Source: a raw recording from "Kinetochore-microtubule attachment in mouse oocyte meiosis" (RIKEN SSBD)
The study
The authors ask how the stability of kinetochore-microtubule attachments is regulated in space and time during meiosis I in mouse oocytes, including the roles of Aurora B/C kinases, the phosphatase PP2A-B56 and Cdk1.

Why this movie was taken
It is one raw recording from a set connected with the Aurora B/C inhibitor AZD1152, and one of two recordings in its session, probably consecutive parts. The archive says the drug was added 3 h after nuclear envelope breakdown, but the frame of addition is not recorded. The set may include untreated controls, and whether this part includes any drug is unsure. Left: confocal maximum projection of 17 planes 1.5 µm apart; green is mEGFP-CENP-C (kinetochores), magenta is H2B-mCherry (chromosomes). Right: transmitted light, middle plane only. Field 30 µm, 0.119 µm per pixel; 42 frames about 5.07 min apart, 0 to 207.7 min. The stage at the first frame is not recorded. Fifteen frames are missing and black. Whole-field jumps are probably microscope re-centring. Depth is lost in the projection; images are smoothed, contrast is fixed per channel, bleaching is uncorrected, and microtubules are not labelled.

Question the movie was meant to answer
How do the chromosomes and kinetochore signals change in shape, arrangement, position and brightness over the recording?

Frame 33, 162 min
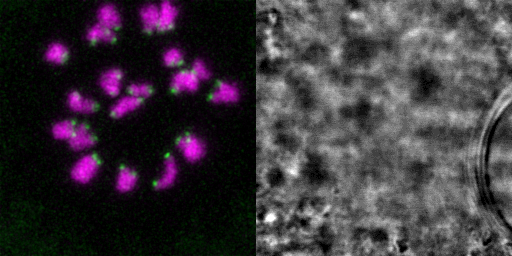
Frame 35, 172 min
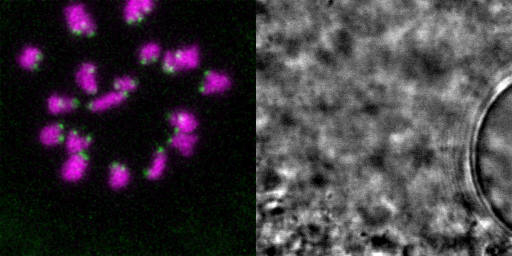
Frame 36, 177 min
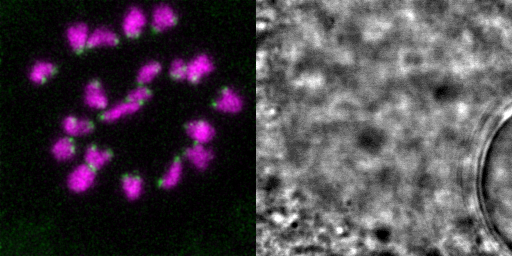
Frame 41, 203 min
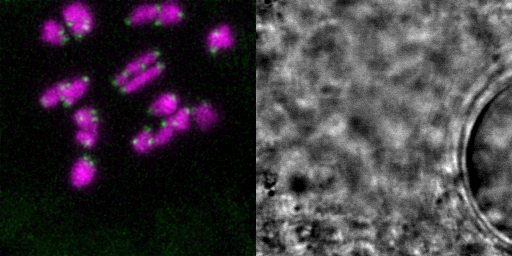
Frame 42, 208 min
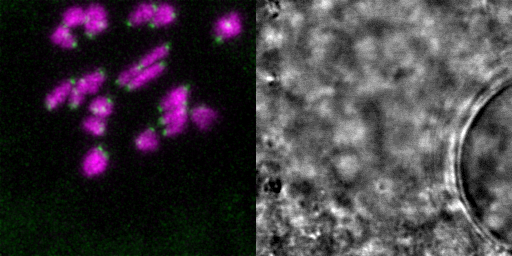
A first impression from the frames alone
Kinetochores switch from facing the middle of the group to lying along a shared axis within one unseen 26 min interval. About nine in ten outer CENP-C foci face inward from 111 to 177 min, but only six to seven in ten do at 203 to 208 min, when central and some peripheral bivalents lie along one oblique axis. The set stays about 22 µm across, so orientation changes before any chromosome plate forms. A transition from a spherical to a bipolar spindle would explain this, but microtubules are unlabelled and the intermediate frames are missing. After more than an hour with nearly constant geometry, the switch could be abrupt (threshold-like) or the end of a slow drift.

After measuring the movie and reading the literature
Oocyte chromosome pairs begin stretching along one axis
In one maturing mouse egg, chromosome pairs that mostly faced the middle of the group later showed a weak common direction, and two of about nineteen were already being stretched before the gap in the recording where a sudden switch had been proposed, so a switch is neither shown nor needed.

The proposed switch is not resolved. Between the last frame before the gap (177 min) and the two after it (203, 208 min), neither the share of kinetochores facing inward nor their order along an axis changes by more than its bootstrap interval. Three-dimensional positions, the missing frames and labelled spindle poles are the tests that would decide it, and none is available.

In early meiosis I the mouse oocyte, which has no centrosomes, forms a round microtubule mass that is later drawn into a two-poled spindle. Here, with the 30 brightest CENP-C foci, 87-100% of outer foci face inward from 111 to 172 min, 79% at 177 min and 75% at 203 and 208 min. Axis order is 0.03-0.19 in frames 19-36 and 0.32-0.34 afterwards, marginally to clearly above a random-rotation null (p 0.06 and 0.01), although one earlier frame, 18, also reached 0.30 (p 0.04). Chromatin coherence rises, with overlapping intervals, around an axis that was already oblique before the gap. The set stays wide and round, with no plate. The general direction of change is therefore credible, and weaker than the first reader stated.

Two of about 19 objects were seen stretching before the gap. A central bivalent lengthened from 3.6 to 4.9 um between 162 and 177 min. An outer one opened from a horseshoe (2.2 um, 137 min) to a near-straight rod (3.7 um, 162 min), then shortened slightly to 3.2-3.4 um. So geometry was not constant beforehand. I withdraw a third pair that seemed to stretch within the gap, because it may be two bivalents end to end. Since one early stretcher is central and one outer, this movie does not show that inner ones go first.

Of three other oocytes, none captures the transition. L15 stays inward-facing but ends too early to test it; L17 shows inward-facing and stretched bivalents together for about 36 min; L2 begins aligned.

The best reading, about 0.8, is ordinary progressive spindle bipolarization. The nearest paper opened states that sequence: spherical spindle, chromosomes on its surface, progressive elongation that stretches homologous pairs. What is left as new is only a facing-direction readout in one oocyte. The source abstract centres on bivalent stretching, but its text could not be found. The drug is unlikely to matter, as the movie ends about 2.8 h after breakdown (inference).

Maximum projection could mimic part of this, since tilting a rod into the plane lengthens it. The visible unbending of the outer bivalent and the steady outline argue against projection as the whole cause, without excluding it. Spindle shape, attachment and force remain untested.

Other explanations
1. Abrupt collective reorientation within 177-203 min: about 0.1. For: S is 0.11-0.17 before and 0.30-0.34 after, and the gap is unseen. Against: the step is not resolved, 2 of about 19 objects began earlier, inward fraction was already 0.79-0.81 at 177 min, L17 is mixed for about 36 min.
2. Whole-group tilt or rotation, or projection alone: about 0.05. Maximum projection could lengthen a rod by tilting it into the plane and could turn sideways foci inward. Against: in-plane rotation cannot turn radial into parallel order; a tilted flat ring should raise outline aspect, which stays 1.04-1.07; C visibly unbends. Not excluded without z.
3. Detection, cropping or sampling noise as the whole of the measured change: about 0.04. For: overlapping intervals, frame 18 with S 0.30, variable clipping at the top edge. Against: several readouts move the same way, and L2 gives high S with the same method.
4. AZD1152 effect: about 0.01-0.03. The movie ends about 2.8 h after breakdown, before the stated addition at 3 h (inference).

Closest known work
Nearest: PMC12457643 (opened), EMBO Rep 2025, Kif11 haploinsufficiency in mouse oocytes. Same: spherical spindle, chromosomes on its surface moving to the prometaphase belt, progressive elongation that stretches homologous pairs, inner ones earlier (it cites Schuh & Ellenberg 2007, Kitajima 2011, Takenouchi 2024, none opened). Differs: labelled microtubules and 3D aspect ratio, not the fraction of kinetochores facing inward; no abrupt switch in the passages read. Left as new: only the facing-direction numbers for one oocyte, which are a descriptive readout of a known process.
PMC7253481 (opened), Nat Commun 2020, Prc1-rich kinetochores. Same: acentrosomal spindle bipolarization in mouse meiosis I. Differs: spindle shape and time to stable bipolarity; facing direction not in the passages read.
PMC3898714 (not opened): biorientation before anaphase; different question.

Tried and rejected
Inward fraction from the local H2B gradient with all foci: rejected, as it read about 0.5 in L15 where inward facing is plain by eye; noise peaks in arms were counted. It also swung widely with centre, radius and cut-off, and showed a larger fall (0.83 to 0.52 and 0.43) that I do not rely on. Watershed with a low threshold: same fault. The 30 or 40 brightest foci recovered a known case; 30 does so better (L15: 0.81-1.00) than 40 (0.58-0.87), so the level depends on the count chosen. Bivalent B withdrawn. Searches did not return the source paper, Kitajima 2011 or Takenouchi 2024.

